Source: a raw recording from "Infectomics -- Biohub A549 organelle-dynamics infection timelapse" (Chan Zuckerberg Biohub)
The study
Live A549 human lung adenocarcinoma cells carrying fluorescent reporters are filmed in 3D on Mantis, a combined label-free and light-sheet fluorescence microscope. With this marker there are three conditions, 81 fields each: uninfected (well B2), dengue virus at MOI 5 (B3) and Zika virus at MOI 5 (B4).

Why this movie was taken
It is one dengue field of a systematic collection made to compare cells over time with and without virus; it was not chosen for what it shows. Left panel: fluorescence, green = CAAX-mScarlet (plasma membrane), magenta = H2B-IFP (nucleus). Right panel: label-free phase of the same field, one plane. There are 11 frames, 120 min apart, from 5 to 25 h after infection (taking the archive's 'hours post perturbation' as the first frame); 0.260 µm per pixel. Fluorescence is a projection that may not span the full cell depth, shown with gamma 0.7 and fixed contrast; the brightest parts can saturate. Bleaching, drift and focus are uncorrected. No channel reports which cells are infected. Fields of one well can overlap, so they are not independent replicates.

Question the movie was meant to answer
What, if anything, changes in the cells' membranes, nuclei and label-free appearance over this period after dengue virus is added?

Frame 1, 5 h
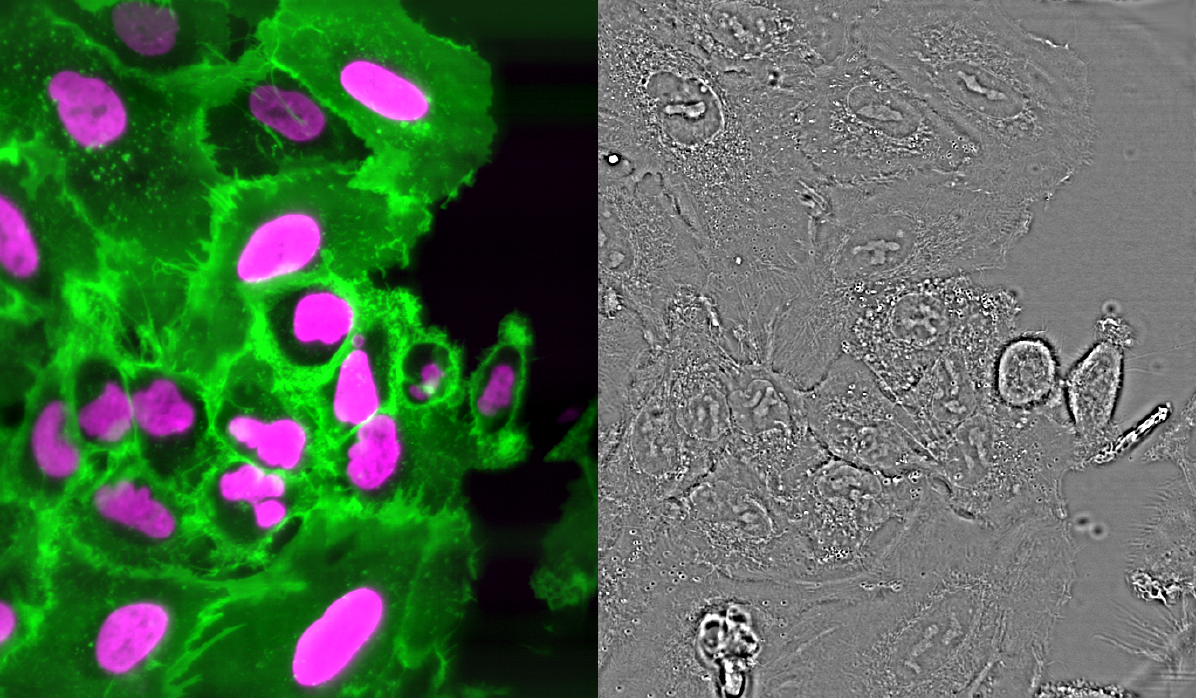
A549 cells are lung epithelial tumour cells that spread, adhere to neighbours and divide as a sheet. CAAX-mScarlet, lipid-anchored to the inner face of the plasma membrane, outlines cell edges, ruffles and fine protrusions, while H2B-IFP marks chromatin and so nuclear shape, division and condensation. In other work, dengue virus enters by endocytosis, translates its RNA at the ER and replicates in remodelled ER membranes, with new virus typically released from roughly 12 to 24 h. Neither reporter labels these steps, so the movie can only show their downstream effects on cell shape, nuclei and survival.

At 5 h most cells are attached and well spread, with broad lamellae bordering the open space, and phase shows intact nuclei with prominent nucleoli and granules around them. The sheet is already uneven: a central cluster of smaller, crowded cells has lobed or indented nuclei, and a small H2B-positive body beside a wedge-shaped nucleus may be a micronucleus. Beside them, two compact, refractile cells with small nuclei are poorly spread. Adjacent and similar in size, they could be recent daughters that have not yet respread, or cells that are loosely attached or stressed, and a bright clump is probably dead-cell debris. Crowding and the genome instability of tumour cells could explain the odd nuclei, so I treat these features as a baseline rather than a dengue effect.

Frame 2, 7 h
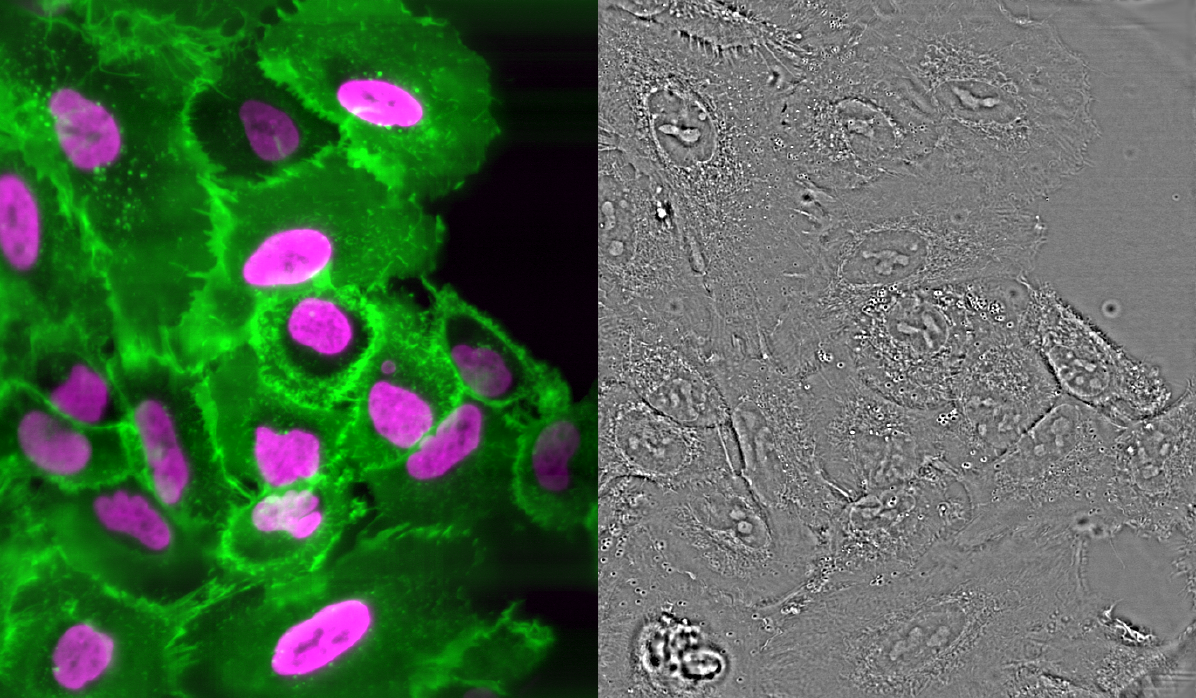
The crowded cluster is loosening and its cells are spreading, the opposite of early virus-induced rounding. The two compact, refractile cells at its edge have probably become the two larger cells now attached along that border, one flat and one still thick and bright-rimmed. Their nuclei have grown from about 60 and 90 µm² to about 150 µm² each, as expected if they are recent daughters whose chromatin is decondensing while they respread. That favours a completed division over lethal stress, although a two-hour gap leaves their identities uncertain. Spreading of this kind normally comes from actin-driven protrusion and new integrin adhesions.

Several nuclei relax with the cells: the wedge-shaped nucleus appears to have become a broad oval, as expected when squeezing by neighbours eases. Its small H2B-positive body persists beside it, supporting a micronucleus. Another central nucleus remains deeply lobed, so crowding does not explain every shape. H2B-IFP is dimmer even in cells that were already flat, so bleaching or focus could contribute, and I do not read it as chromatin loss.

Phase still shows distinct nucleoli, and no mitosis in progress or new death is evident. Nothing here points specifically to dengue.

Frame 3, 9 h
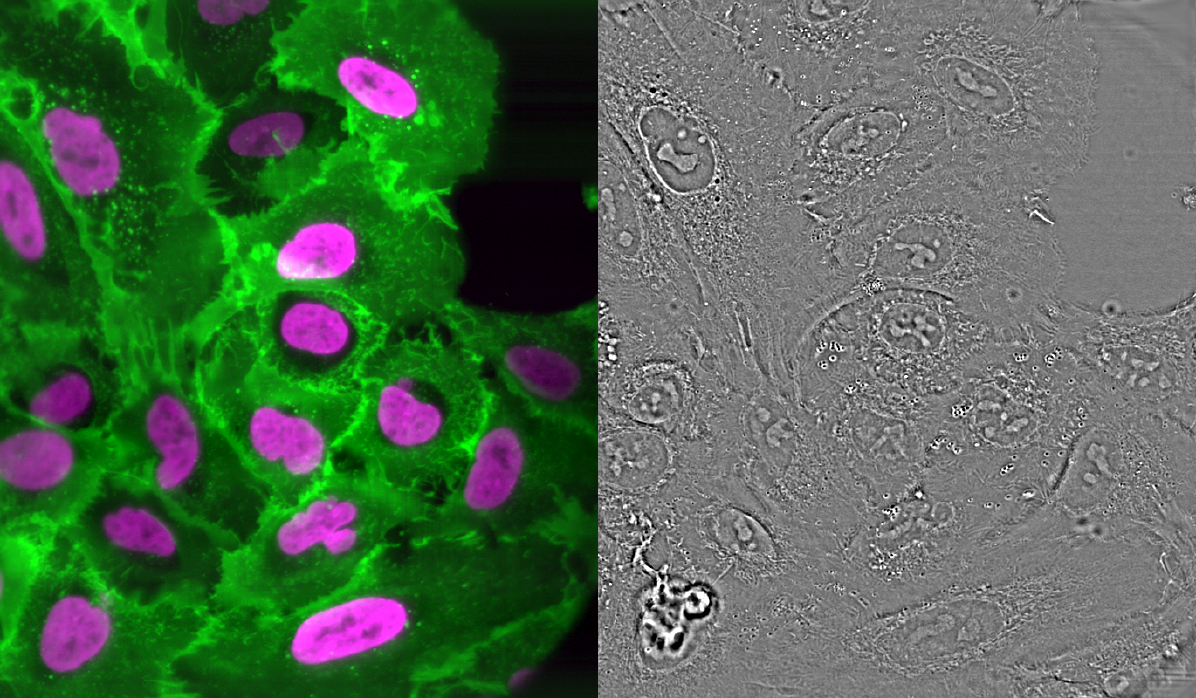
The cluster keeps spreading and moving into free space. The cell with the dim nucleus at its outer edge, thick and bright-rimmed in phase at 7 h, has flattened and shifted outward, and the gap beside it has narrowed. This implies that actin protrusion and adhesion still work, with no sign of virus-induced rounding.

The nucleus beside the probable micronucleus, a broad oval at 7 h, is now deeply notched, and the micronucleus sits against it. A CAAX-poor pocket fills the notch, perhaps a juxtanuclear mass of organelles or cytoskeleton pressing inward. Dengue-remodelled ER could do this, but a neighbour already had a CAAX-poor perinuclear zone, so it is not specific. Nearby, one nucleus is now bilobed and another stays deeply lobed. This weakens my earlier link between spreading and nuclear rounding.

Refractile granules, possibly lipid droplets or lamellar-type bodies, persist among the central cells. I see no mitosis or new death.

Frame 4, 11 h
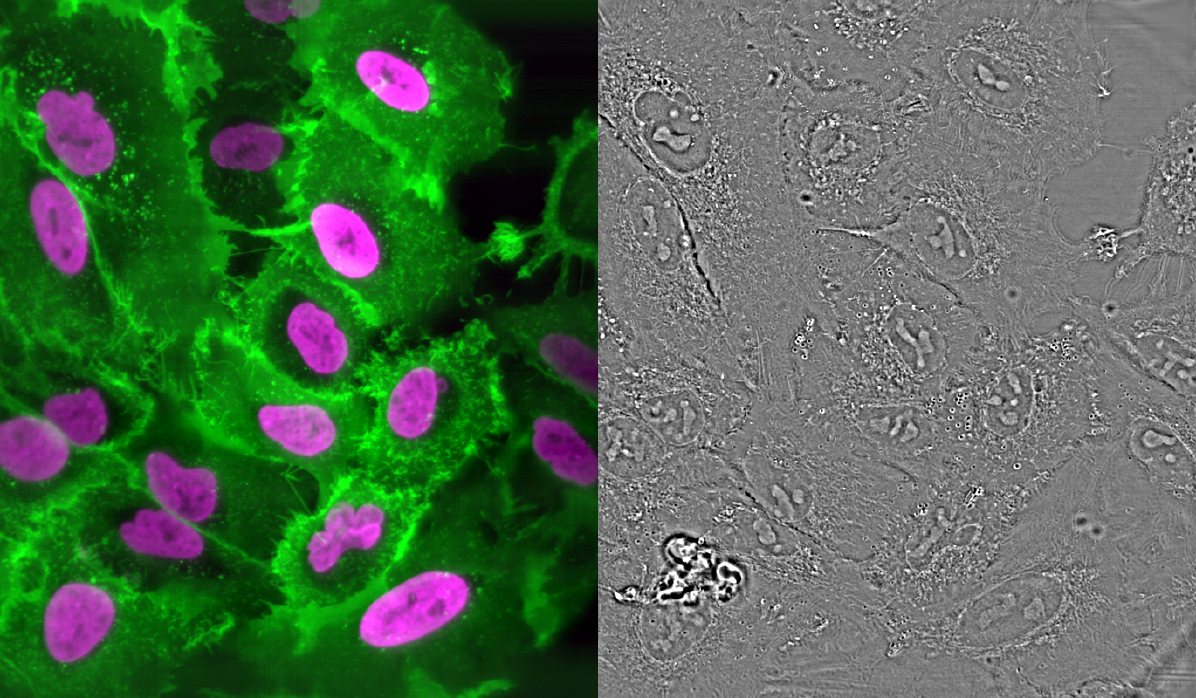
The open space beside the cluster shrinks to less than half its 9 h area, as surrounding cells advance and another cell enters it with a tufted process. Within the cluster, two central cells now seem to be pulling in rather than spreading. The cell with the deeply lobed nucleus has a more compact, spiky outline, and it and the micronucleus-bearing cell carry dense CAAX-rich tufts, probably microvilli or small ruffles storing membrane as the spread area shrinks. A shift in focus toward the upper surface could exaggerate this. Threads across a nearby gap look like retraction fibres. Dengue stress is possible, but ordinary motility cycles would look alike.

The notched nucleus is a smooth oval again and the bilobed one pear-shaped, so those indentations were reversible, probably from changing cytoskeletal or organelle pressure. The deep lobes of the third nucleus persist. The micronucleus remains a separate body against its nucleus, still holding H2B.

Above, a cell trails a thin tail, consistent with migration. Nucleoli remain distinct, and I see no mitosis or new death.

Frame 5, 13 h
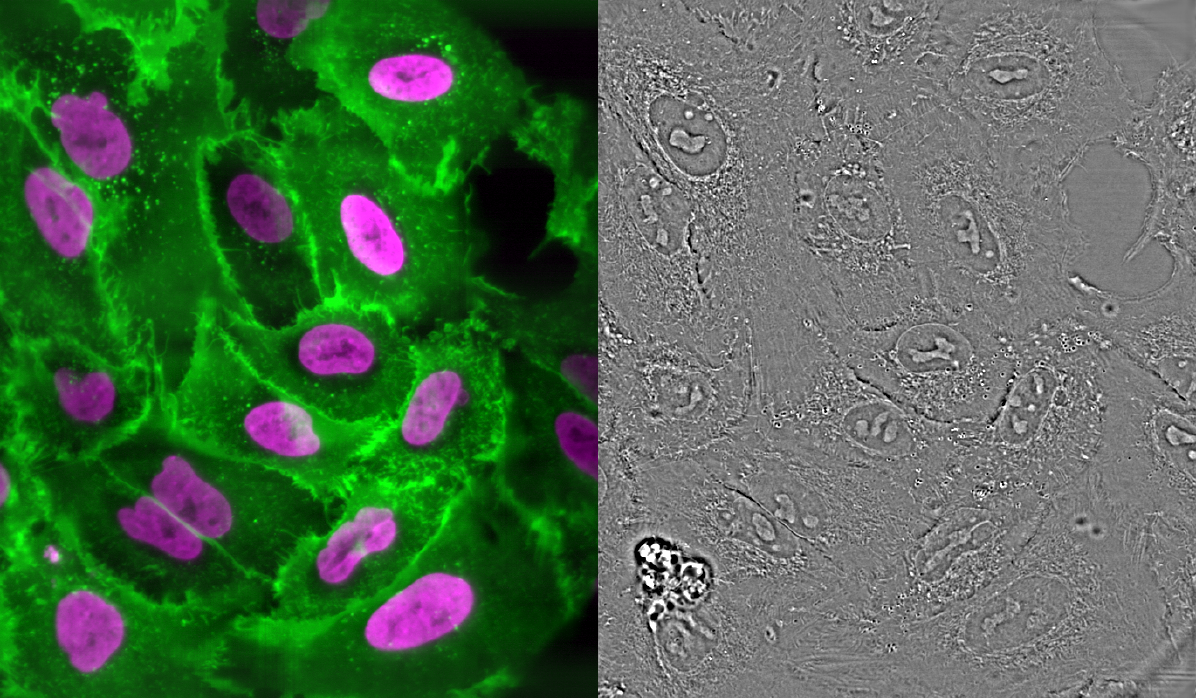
The sheet is still migrating, so motility works at 13 h, although its open space has shrunk only modestly, by roughly a tenth, since 11 h. The cell that had sent a tufted process into the gap has replaced it with a broad lamella along the far side, leaving a smooth, concave-edged hole. The cell with the thin tail has lost it as its nucleus moved forward, as expected when rear adhesions release, and the dim-nucleus cell has moved in behind it.

Lower down, the micronucleus-bearing cell keeps its CAAX-rich tufts, but they look finer, and its deeply lobed neighbour is less spiky. This weakens my suggestion of progressive retraction. That lobed nucleus is now longer, with its lobes drawn together into folds, so even its shape is changeable. The probable micronucleus remains attached. CAAX signal crosses part of several nuclei, probably from overlapping neighbours or membrane folds.

A small H2B-positive body now appears in the refractile clump, supporting dead-cell debris. I see no mitosis or new death, and nothing specific to dengue.

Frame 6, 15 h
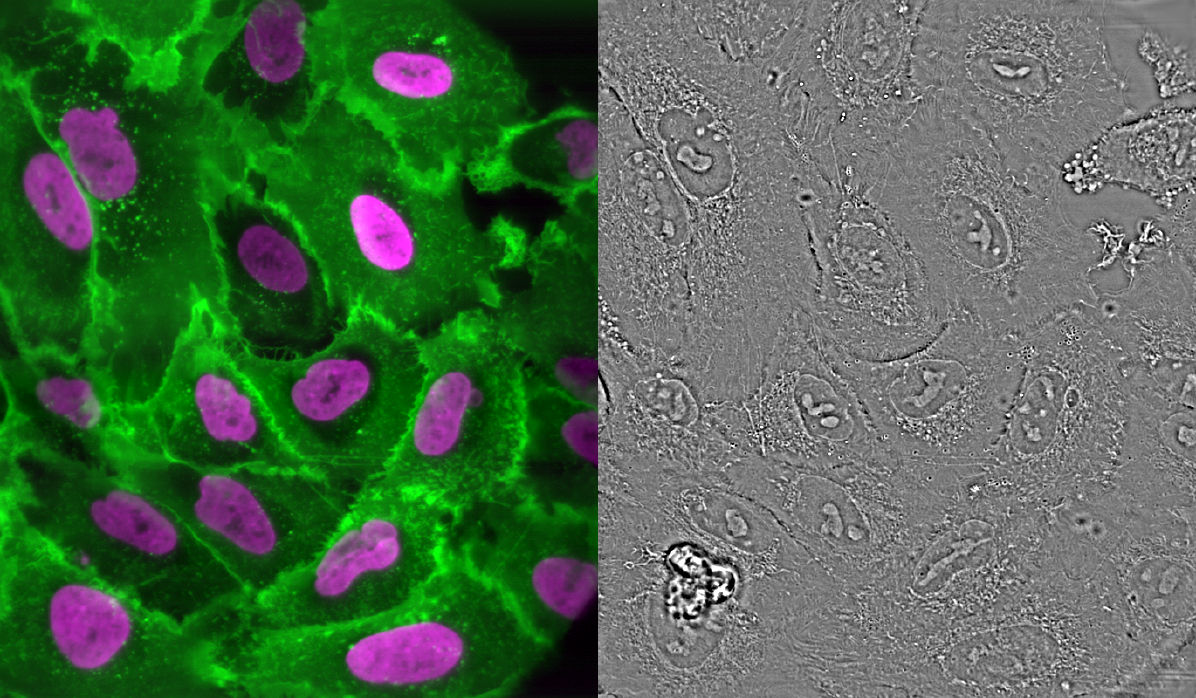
The sheet is still rearranging, and its open gap is closing further. A thick, refractile cell has pushed in from the side, bringing its nucleus into view. Its advancing end carries round blebs, and branched, CAAX-rich folds lie just ahead, probably upright ruffles. Blebbing can accompany migration on weak adhesions, but it is also an early stress or death sign, so this cell is one to follow. Its partly visible nucleus is not obviously condensed.

Above the central cluster, the cell with a dim nucleus and little CAAX signal has narrowed as its nucleus moved toward the cluster. Fine threads cross the CAAX-poor gap at its lower border, probably retraction fibres left where contacts are peeling.

Two nuclei that were pressed against a shared membrane have separated, and a neighbouring nucleus has lost most of its overlying CAAX signal, supporting cell overlap there. The probable micronucleus and CAAX-rich tufts persist. Nucleoli remain distinct, with no mitosis, definite death or dengue-specific change.

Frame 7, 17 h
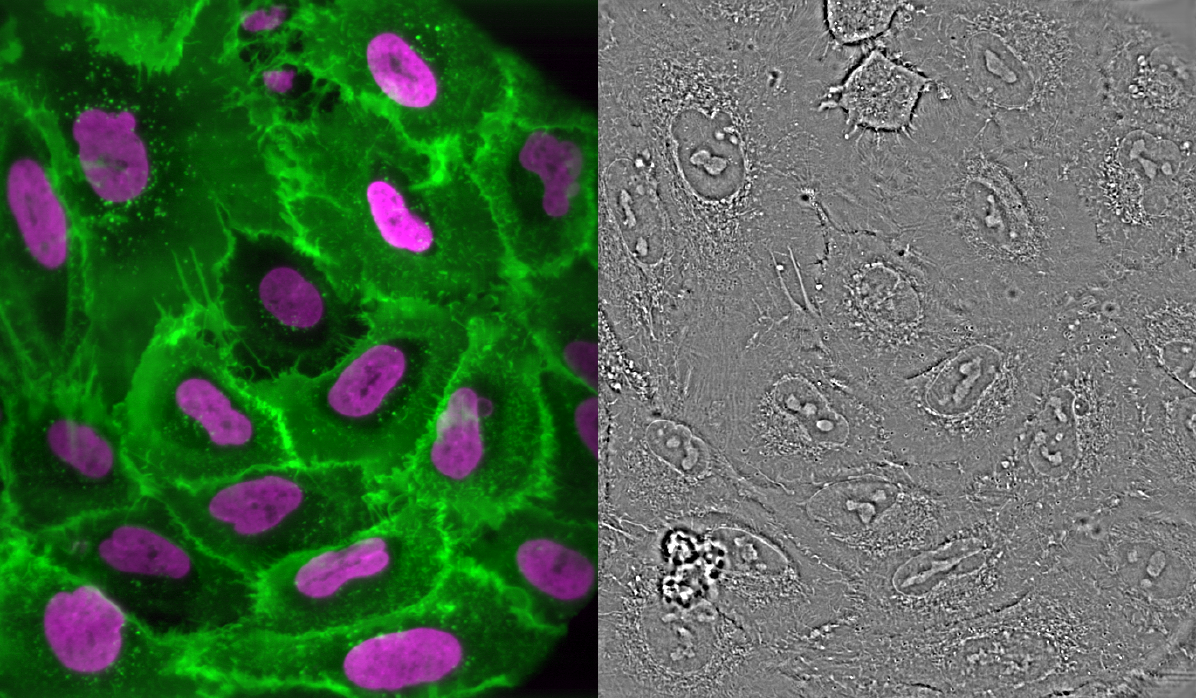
A cell at the upper edge has probably divided. Where one dim-nucleus, CAAX-poor cell lay at 15 h, two small, similarly dim H2B bodies now sit in two thick, polygonal cells, as expected for daughters between late mitosis and respreading. Spiky threads around them are probably retraction fibres that kept the rounded mother anchored. Mitosis itself fell between frames; apoptotic fragmentation is less likely given two separate, similar-sized cells. The pair resembles the two compact cells at 5 h, which supports reading those as recent daughters too.

The blebbing cell I was following appears to have spread and joined its neighbours, closing the gap. Its blebs are gone and its nucleus is lobed but not condensed, so blebbing was probably transient motility, not death.

Beside the dim-nucleus cell in the centre, long straight fibres show continuing edge retraction, and a bright nucleus nearby has become bent. The probable micronucleus persists. Division and adhesion therefore continue in this field, although individual infection status remains unknown.

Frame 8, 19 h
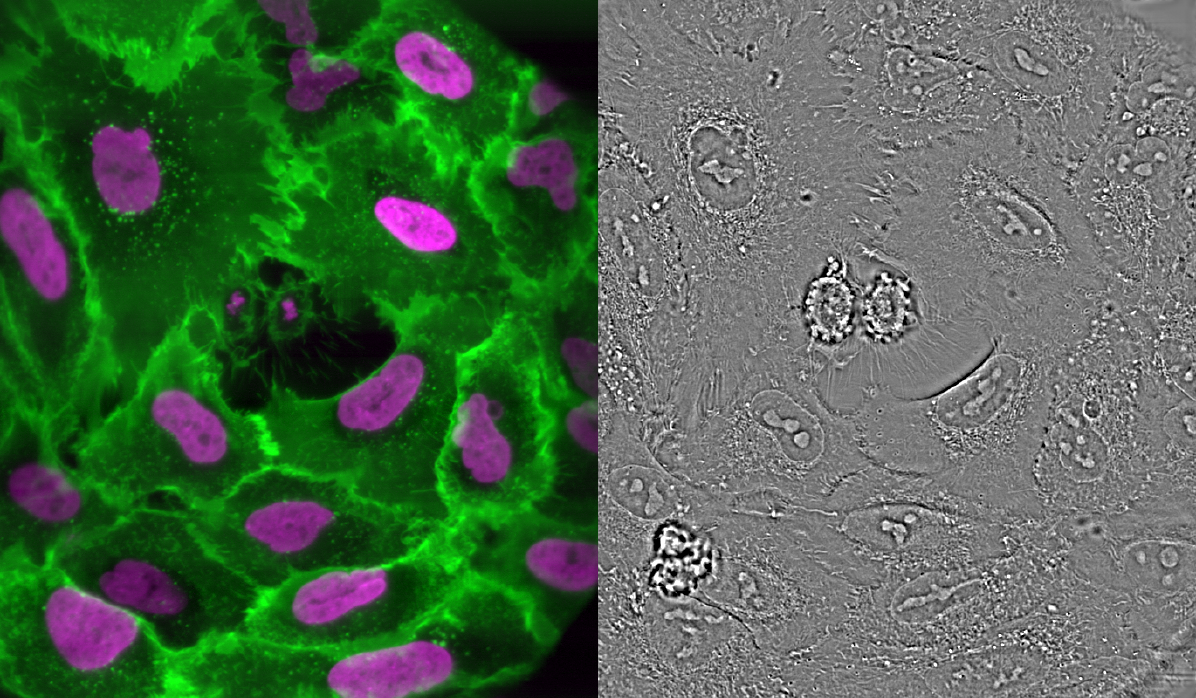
The dim-nucleus, CAAX-poor cell in the centre has very probably divided. Its single interphase nucleus at 17 h is replaced by two small, compact H2B bodies, one in each of two adjacent, similar-sized round cells, as expected around telophase, when chromatin is still condensed and the daughters have not respread. Rounding emptied most of the mother's footprint, leaving radiating retraction fibres and a bare gap bordered by a neighbour's smooth, concave edge. That edge shape suggests contractile tension. The bumpy surfaces in phase fit cortical blebbing during cytokinesis, but apoptosis can also bleb, so respreading is the test.

The upper-edge pair appears to have passed that test: in place of its two small H2B bodies are larger, lobed nuclei in flattened cells, supporting division over death.

Elsewhere, the bent bright nucleus is oval again, and the micronucleus persists. Cell-cycle progression therefore continues at 19 h, though these dividing cells may be uninfected.

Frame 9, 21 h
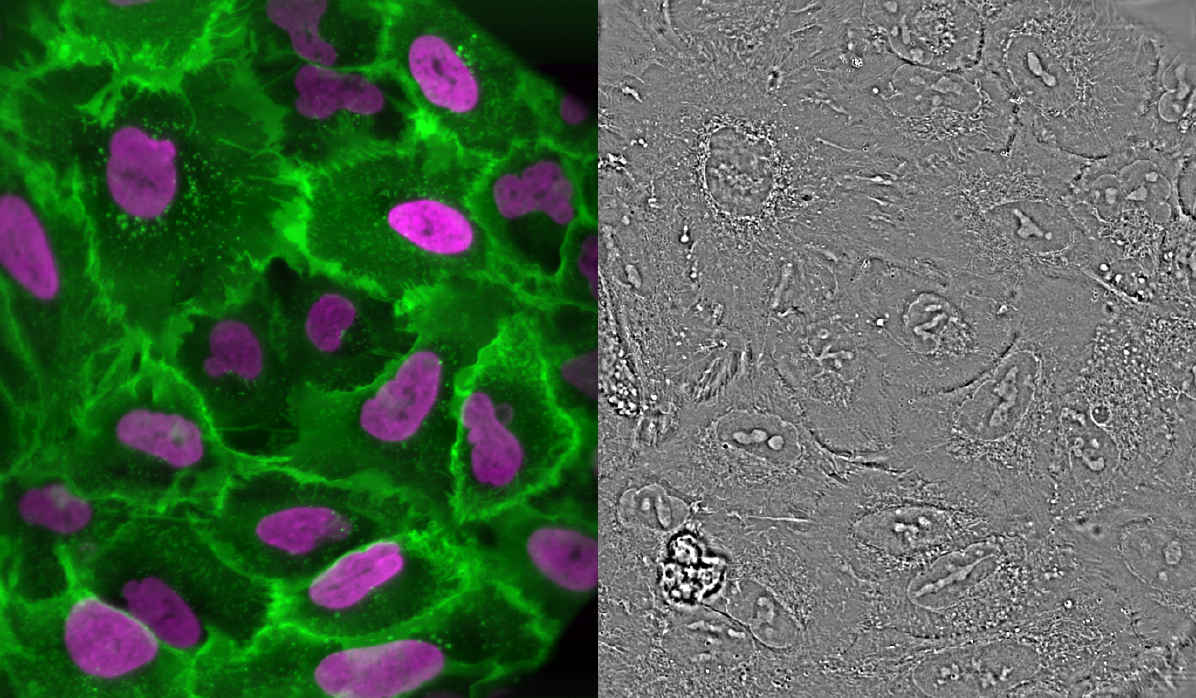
The central pair has passed the respreading test, so the 19 h event was a division, not apoptosis. The two compact H2B bodies have become larger interphase nuclei that sit farther apart, as chromatin decondenses and the nuclear envelope re-forms. The round, bumpy cell bodies have flattened over most of the bare gap, and the radiating retraction fibres are largely gone. The daughters keep their mother's low CAAX signal, and irregular internal structures in phase fit re-forming nucleoli. One daughter nucleus carries a small, apparently attached lobe, perhaps from a lagging chromosome; the other is notched. The upper-edge daughters also remain lobed, so mitosis contributes to this field's irregular nuclei without invoking dengue.

A different nuclear change appears in a large, flat cell above and to one side. Its single large nucleolus, stable from 5 to 19 h, has broken into many small pieces, and the matching H2B-poor hole is now irregular. Neighbouring nucleoli stay compact, so a focus shift alone is unlikely. The nucleus is not condensed and the cell stays spread; altered ribosomal RNA synthesis, nucleolar stress or preparation for mitosis could explain it. Dengue capsid protein can disrupt nucleoli in neurons (PMC5709411), but nothing here shows that this cell is infected.

The older probable micronucleus has swollen to about 5.5 µm from about 3.5 µm at 5 h, with its H2B now mainly at the rim. I see no clear new death.

